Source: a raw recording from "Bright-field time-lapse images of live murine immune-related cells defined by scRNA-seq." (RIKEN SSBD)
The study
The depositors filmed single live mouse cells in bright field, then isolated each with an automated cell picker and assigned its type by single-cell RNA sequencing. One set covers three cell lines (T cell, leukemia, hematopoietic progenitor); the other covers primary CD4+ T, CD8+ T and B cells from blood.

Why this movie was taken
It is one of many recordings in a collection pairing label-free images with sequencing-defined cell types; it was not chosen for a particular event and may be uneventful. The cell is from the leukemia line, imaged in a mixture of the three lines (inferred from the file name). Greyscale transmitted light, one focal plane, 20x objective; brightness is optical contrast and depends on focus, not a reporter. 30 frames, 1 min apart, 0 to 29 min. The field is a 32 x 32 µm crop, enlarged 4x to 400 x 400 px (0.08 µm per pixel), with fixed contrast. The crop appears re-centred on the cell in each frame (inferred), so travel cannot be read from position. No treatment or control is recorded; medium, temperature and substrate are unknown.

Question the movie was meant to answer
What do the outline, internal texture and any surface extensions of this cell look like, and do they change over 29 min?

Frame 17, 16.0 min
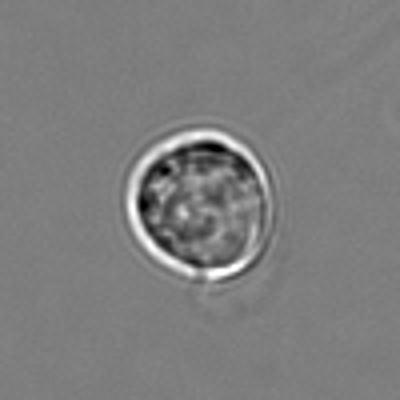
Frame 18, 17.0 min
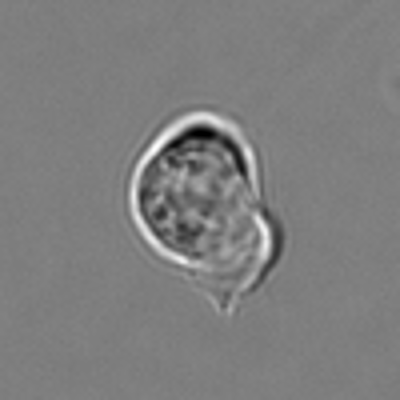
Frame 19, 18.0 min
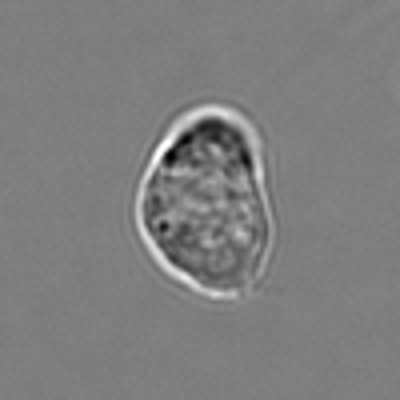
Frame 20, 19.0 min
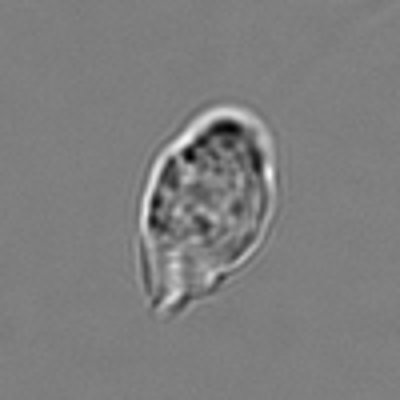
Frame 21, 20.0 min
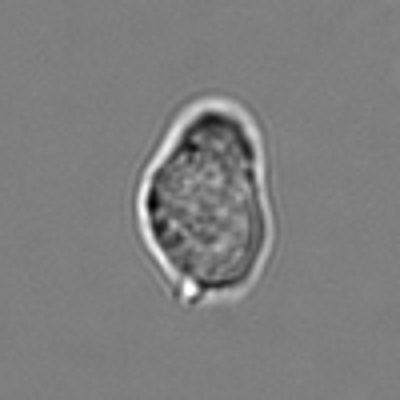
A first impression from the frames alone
Strong internal folds come one minute before smooth, faint extensions. A bright internal band at 15 min is followed by a faint veil at 16 min, a bright crescent at 24 min by a smooth lobe at 25 min, and a streaked flank patch at 28 min by a smooth sheet at 29 min. This ordering is not pooled in the notes. The folds may be membrane stored on the top or bottom surface that then unfolds outward, which would explain how large sheets appear within a minute without pleats. The sites match well at 24-25 min but are displaced in the other pairs. The smooth sheet at 9 min lacks such a precursor, and the band at 10 min is followed only by a narrow rim.

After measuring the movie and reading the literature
Bright folds track retraction, not coming smooth sheets
In one crawling leukaemia cell, 3 of 5 bright internal creases came a minute before a faint smooth protrusion, but none of 3 sister cells showed this order above chance; in those sisters the creases appeared as the cell's outline shrank, so they are more likely ordinary wrinkling or overlap of a withdrawn protrusion than a store that opens into sheets.

The tests that would prove membrane folding, a membrane label and focal stacks, cannot be run here, and the repeat test came out against the proposed ordering.

This leukaemia cell extends and withdraws a changing front opposite a stable bright dome. The reader's structures are there: a bright band at 15 min, a crescent at 24 min and a streaked patch at 28 min, each followed a minute later by a faint veil, a smooth lobe and a thin sheet. Background and noise are steady and no frame is duplicated.

The ordering is weak. By eye, a smooth extension followed 3 of 5 fold frames and 1 of 24 others (p=0.033); counting two strips at protrusion bases, 3 of 7 (p=0.067). Automated scores gave p=0.07 to 0.28. These frames suggested the idea. Fold and sheet agree in place in 1 of 3 pairs, and that strip is still present beside the lobe. In three sister cells the hits were 0 of 7, 1 of 9 and 1 of 5, none above chance; what followed was mostly ruffled, pleated or elongated. The scoring was not blind.

What recurs is shrinkage of the outline. An automated measure of bright interior, scaled to cell size and excluding clipped frames, rose as area fell in 3 of 3 sisters (rho -0.49 to -0.65, p<0.01), and not significantly in 2 of 2 round cells of other lines. In the main movie it was weak (rho -0.25, p=0.10). There, three of the five largest area falls carry the proposed precursors, but two carry no fold. Later re-growth was significant in only 1 of 3 sisters.

I infer that a withdrawn front wrinkles or overlies the body and refracts light, and that the next protrusion follows as part of the usual cycle. Projection could have produced it: with one focal plane, a sheet raised over the body would make a bright band and shrink the outline, then lie flat a minute later. No frames were averaged or dropped, and the 4x enlargement cannot create micrometre bands, but one-minute sampling hides what connects each pair.

The nearest known work is surface wrinkles serving as a membrane reservoir in neutrophils (PMC5575107). Invaginations form during bleb expansion in Ba/F3 cells (PMC13213987), and HL-60 sheets are hard to identify in projections (PMC5614560). The record says nothing on this. What is left as new is small: a label-free band that tracks outline shrinkage in three sister cells.

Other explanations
1. The same protrusion seen in projection or out of focus (about 25%): a raised sheet or lobe over the body, later lying flat outside it. For: bright strips sit at the base of protrusions already out at 3 and 7 min; strip and lobe coexist at 25 min; raising a sheet would also shrink the outline. Against: the 15 min band is central and the next veil is 78 degrees away. Needs focal stacks; not testable here.

2. Selection or chance in a cell that protrudes often, as the full account of the ordering (about 8%). For: hypothesis-generating frames, p=0.03-0.28 depending on scoring, no sister repeat. Against: 3 of 5 against 1 of 24 in the source cell.

3. Fold as a reservoir that unfolds into the smooth sheet (about 5%). For: 24-25 min pair within 16 degrees; reservoirs are known in leukocytes. Against: 2 of 3 pairs displaced, strip persists beside the lobe, the smooth sheet at 9 min lacks an internal fold (only a strip two minutes earlier, at 7 min), 0 of 3 sisters.

4. Focus shift or display artefact (about 2%): background, noise and dome halo are steady; local height changes are covered by rival 1.

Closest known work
Nearest: PMC5575107 (opened). Live neutrophils have a wrinkled surface with about 150% extra membrane that smooths during spreading and phagocytosis. Same: round leukocytes hold folded surface that is lost on extension. Differs: sub-resolution wrinkles by FRAP, not micrometre bright bands. Left as new: only a label-free, per-minute link between bright bands and outline shrinkage in 3 of 3 sister leukaemia cells, an expected result.

PMC13213987 (opened): in Ba/F3 blebs, invaginations form at the bleb base during expansion; its introduction cites unfolding of pre-existing invaginations to feed blebs. Same: inward structure beside a smooth protrusion. Differs: concurrent, much finer, labelled membrane.

PMC5614560 (opened): HL-60 pseudopods are thin free-standing sheets and rosettes not easily identified in 2D projections. Supports the projection rival; no fold-before-sheet claim in the passages read.

PMC4807848 (abstract only): rapid rounding leaves excess surface stored in bleb-like protrusions. Same principle, different structure.

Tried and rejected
First fold/faint-area measure: no lag-1 association in the main movie, but missed the 25 min lobe; the same measure gave one nominal lag-1 hit (plate15_17, p99 brightness, rho 0.39, p=0.018) among many tests, not seen in plate14_73 or plate13_84. Second segmentation broke up the body; discarded, including its contrary fold-area rho of +0.49. Third worked in the main movie but marked halo as fold in nearly every sister and control frame. Visual scoring, declared non-blind, replaced it; a deeper-margin automated measure then checked the shrinkage link. High-gain views clipped and were replaced by a background-subtracted stretch. The last literature search was refused at the limit.

